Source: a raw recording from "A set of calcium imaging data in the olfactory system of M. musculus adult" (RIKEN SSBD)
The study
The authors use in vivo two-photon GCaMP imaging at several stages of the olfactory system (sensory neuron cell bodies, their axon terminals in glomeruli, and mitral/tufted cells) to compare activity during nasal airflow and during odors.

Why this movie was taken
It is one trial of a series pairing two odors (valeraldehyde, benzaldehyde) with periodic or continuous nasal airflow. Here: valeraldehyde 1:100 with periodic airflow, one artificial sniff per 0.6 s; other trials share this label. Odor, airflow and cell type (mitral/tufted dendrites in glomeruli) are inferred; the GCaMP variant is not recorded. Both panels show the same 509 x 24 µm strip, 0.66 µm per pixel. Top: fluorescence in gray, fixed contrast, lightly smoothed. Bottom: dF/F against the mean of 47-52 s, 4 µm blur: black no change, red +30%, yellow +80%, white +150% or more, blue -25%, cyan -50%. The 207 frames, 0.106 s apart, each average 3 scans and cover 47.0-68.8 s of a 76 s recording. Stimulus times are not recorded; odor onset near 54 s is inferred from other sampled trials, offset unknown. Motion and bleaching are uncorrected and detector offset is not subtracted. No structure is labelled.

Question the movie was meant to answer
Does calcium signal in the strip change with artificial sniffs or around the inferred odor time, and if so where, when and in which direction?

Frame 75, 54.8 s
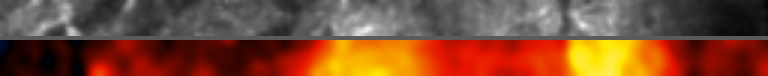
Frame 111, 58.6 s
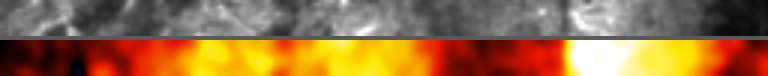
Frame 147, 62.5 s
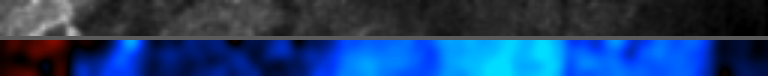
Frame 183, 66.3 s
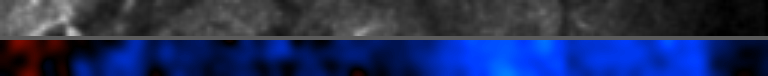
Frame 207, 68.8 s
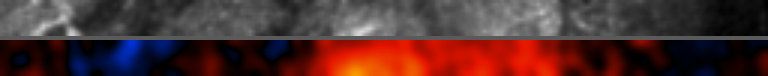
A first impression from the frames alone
Post-odor calcium falls well below the between-sniff trough, exposing a tonic component. Seen: before the odor the tissue between the hotspots bottoms out at about a quarter below its mean each sniff. After about 61 s it sits at half or more below. Beyond the gap calcium settles about 30% below its mean, although pre-odor sniff troughs there were shallow. Losing the sniff bursts alone should return calcium to a between-sniff floor. Going far below it means either that those troughs were not a floor, because calcium summates or tonic drive continues between sniffs, or that the dendrites are actively held down. Known: suppression in these dendrites mostly accompanies reduced glutamate input (PMC8059884). Inference: mitral/tufted tufts carry a standing sensory or intrinsic drive that odor history can switch off for about two seconds, most strongly where airflow sensitivity is highest.

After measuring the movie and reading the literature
Smell leaves nerve tufts briefly below resting calcium
For a few seconds after a smell ends, calcium in one strip of mouse olfactory bulb falls below its lowest level between puffs of plain air, and in two of two trials with steady airflow it also falls below the steady level, suggesting that ongoing activity in plain air is briefly lost after a smell.

The deciding test, stopping airflow without odor, is not in the movies opened, and no measurement here identifies a cause.

Each puff of air raises calcium in these inferred mitral/tufted tufts. The first reader noticed that after odor the tissue sinks well below the trough between puffs. It does. In the stretch ending at the dark gap, troughs average 36% below the mean and the post-odor minimum is 76% below. My first bin count used a criterion that chance often meets; a stricter one, below the absolute pre-odor minimum, holds in 46 to 51 of 51 tissue bins in each of six movies, and in 25 of 25 in the four stretches right of the left hotspot. The far-left reference does not dim consistently, image shift is under half a micrometer, and in this movie the left hotspot keeps the puff rhythm. Percentages depend on detector offset; the ordering does not.

Does the dip expose a tonic component? In the periodic trials, tests disagree. The decay measured at odor offset is slow enough to leave troughs about as high as those seen, or higher. But odor may clear slowly, and the first puff responses during recovery leave smaller residuals, so decay covers most of the trough in the key stretch and perhaps half of it just beyond the gap. The remainder may be tonic drive or broader transients.

The continuous-airflow trials are clearer. With no bursts to sum, calcium before odor stands at 1.6 to 2.4 times the post-odor floor in the four stretches, in two of two trials. It then stays beyond 3 SD below its mean for 2.0 to 6.9 s, against at most one frame before odor. Ongoing signal under steady air is thus seen and its loss is seen. I no longer claim a floor common to both airflow patterns: reference brightness differs nearly twofold between movies, floors differ between odors, and the left hotspot does not match.

Reduced input after sensory adaptation is my leading explanation (about 55%), consistent with reports that mitral/tufted suppression accompanies reduced glutamate. Active inhibition and a partial fall in airflow remain possible. The claim that the effect is strongest where airflow sensitivity is highest is weak.

Airflow-dependent basal glomerular activity is already published, as is odor habituation. What is left as new is the transient loss of that activity after odor. All six movies show what appears to be one strip, and the probable source paper could not be read.

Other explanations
Active inhibition in the bulb (granule or periglomerular cells, feedback): not excluded, about 25%.
Reduced airflow from valve switching at odor offset: complete loss is unlikely because A keeps the sniff rhythm in the main movie, but A's modulation also fell by about 40%, so a partial drop is open, about 15%. Against it, D keeps sniff modulation after benzaldehyde, and continuous-airflow recovery differs by stretch (half-recovery 1.0-4.6 s).
Odor acting as antagonist while clearing: about 5%; B-E were all excited by both odors.
Slow drift or focus change: not the cause of the abrupt dip, since the left reference holds within each movie. It may contribute to incomplete recovery in continuous trials (C at 0.85 and 0.81 of its pre-odor mean after 67 s). Bleaching, motion, laser dip or blood absorption as main cause: under 3%.
Averaging and display: averaging three scans attenuates the sniff fundamental by about 5% and its second harmonic by 19%, too little to turn the troughs into the floor and irrelevant to the continuous trials. Gamma and offset change percentages, not order. The 47.0-68.8 s excerpt removes any airflow-off baseline and full recovery.

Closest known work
Nearest: PMC13116878 (passages read). Awake mouse glomeruli (sensory axons, periglomerular and mitral/tufted cells together) have stable basal calcium driven partly by airflow, lowered by nostril plugging and TTX. Same: standing, airflow-dependent activity. Left as new: its transient loss after a few seconds of odor, below both the sniff trough and the steady-flow level.
PMC8059884 (passages read): mitral/tufted calcium suppression nearly always accompanies reduced glutamate; its suppression window ends 0.5 s after odor offset.
PMC4585128 (passages read): 30 s of odor reduces later odor responses for minutes; much slower, tested with odor.
PMC6597857 (passages read): artificial inhalation at 0.25 Hz; clean-air responses rare. No post-odor floor in those passages.
PMC3578271 (passages read): OFF and inhibited juxtaglomerular cells; says inhibited signals had not been seen in sensory axon recordings.
PMC5719977 and PMC6397952 (passages read): history dependence and concentration decrements; no matching floor measurement in those passages.
PMC4672005 (passages read): odor intensity and adaptation; none on a post-odor floor.
PMC7378796 (passages read): sniff-locking without odor.
PMC8474650 (opened): no passage on undershoot matched.
PMC3761593, on odor 'afterimages', is not in the open collection.

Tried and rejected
Same floor whatever the airflow pattern: withdrawn. Floors in B-E agree within an odor (valeraldehyde 8.6/8.5, 6.8/6.2, 10.1/9.8, 3.8/3.7, movies 54/52), but A does not (14.9/16.7), valeraldehyde and benzaldehyde floors differ (D about 10 versus 12), and left-reference brightness ranges from 36.7 to 19.5 across movies, so absolute comparison between movies is unsafe.
Decay alone accounting for every trough: withdrawn, because early recovery sniffs leave smaller residuals than pre-odor, especially in D. Undoing the gamma or not does not change this.
51 of 51 bins by 10th percentile: replaced, since chance passes most bins.
'Strongest where airflow sensitivity is highest': the drop correlates with sniff amplitude in periodic movies (rho -0.78 to -0.89), but shared F0 and summation make this expected. Under continuous valeraldehyde, steady/floor ratios are nearly equal in B-E (2.17-2.41), only A low at 1.16.
Drop scaling with odor response: rho -0.02 to 0.22 in periodic movies, -0.69 and -0.79 in continuous ones; inconsistent.
'About two seconds': varies. First sniff in C returns by 61.9-63.0 s; continuous trials stay low for 2.0-6.9 s in B-E.
B overshoots afterward in 4 of 4 periodic trials (1.41-1.47 times its pre-odor mean); not explained here.
One script failed on syntax and was rerun.

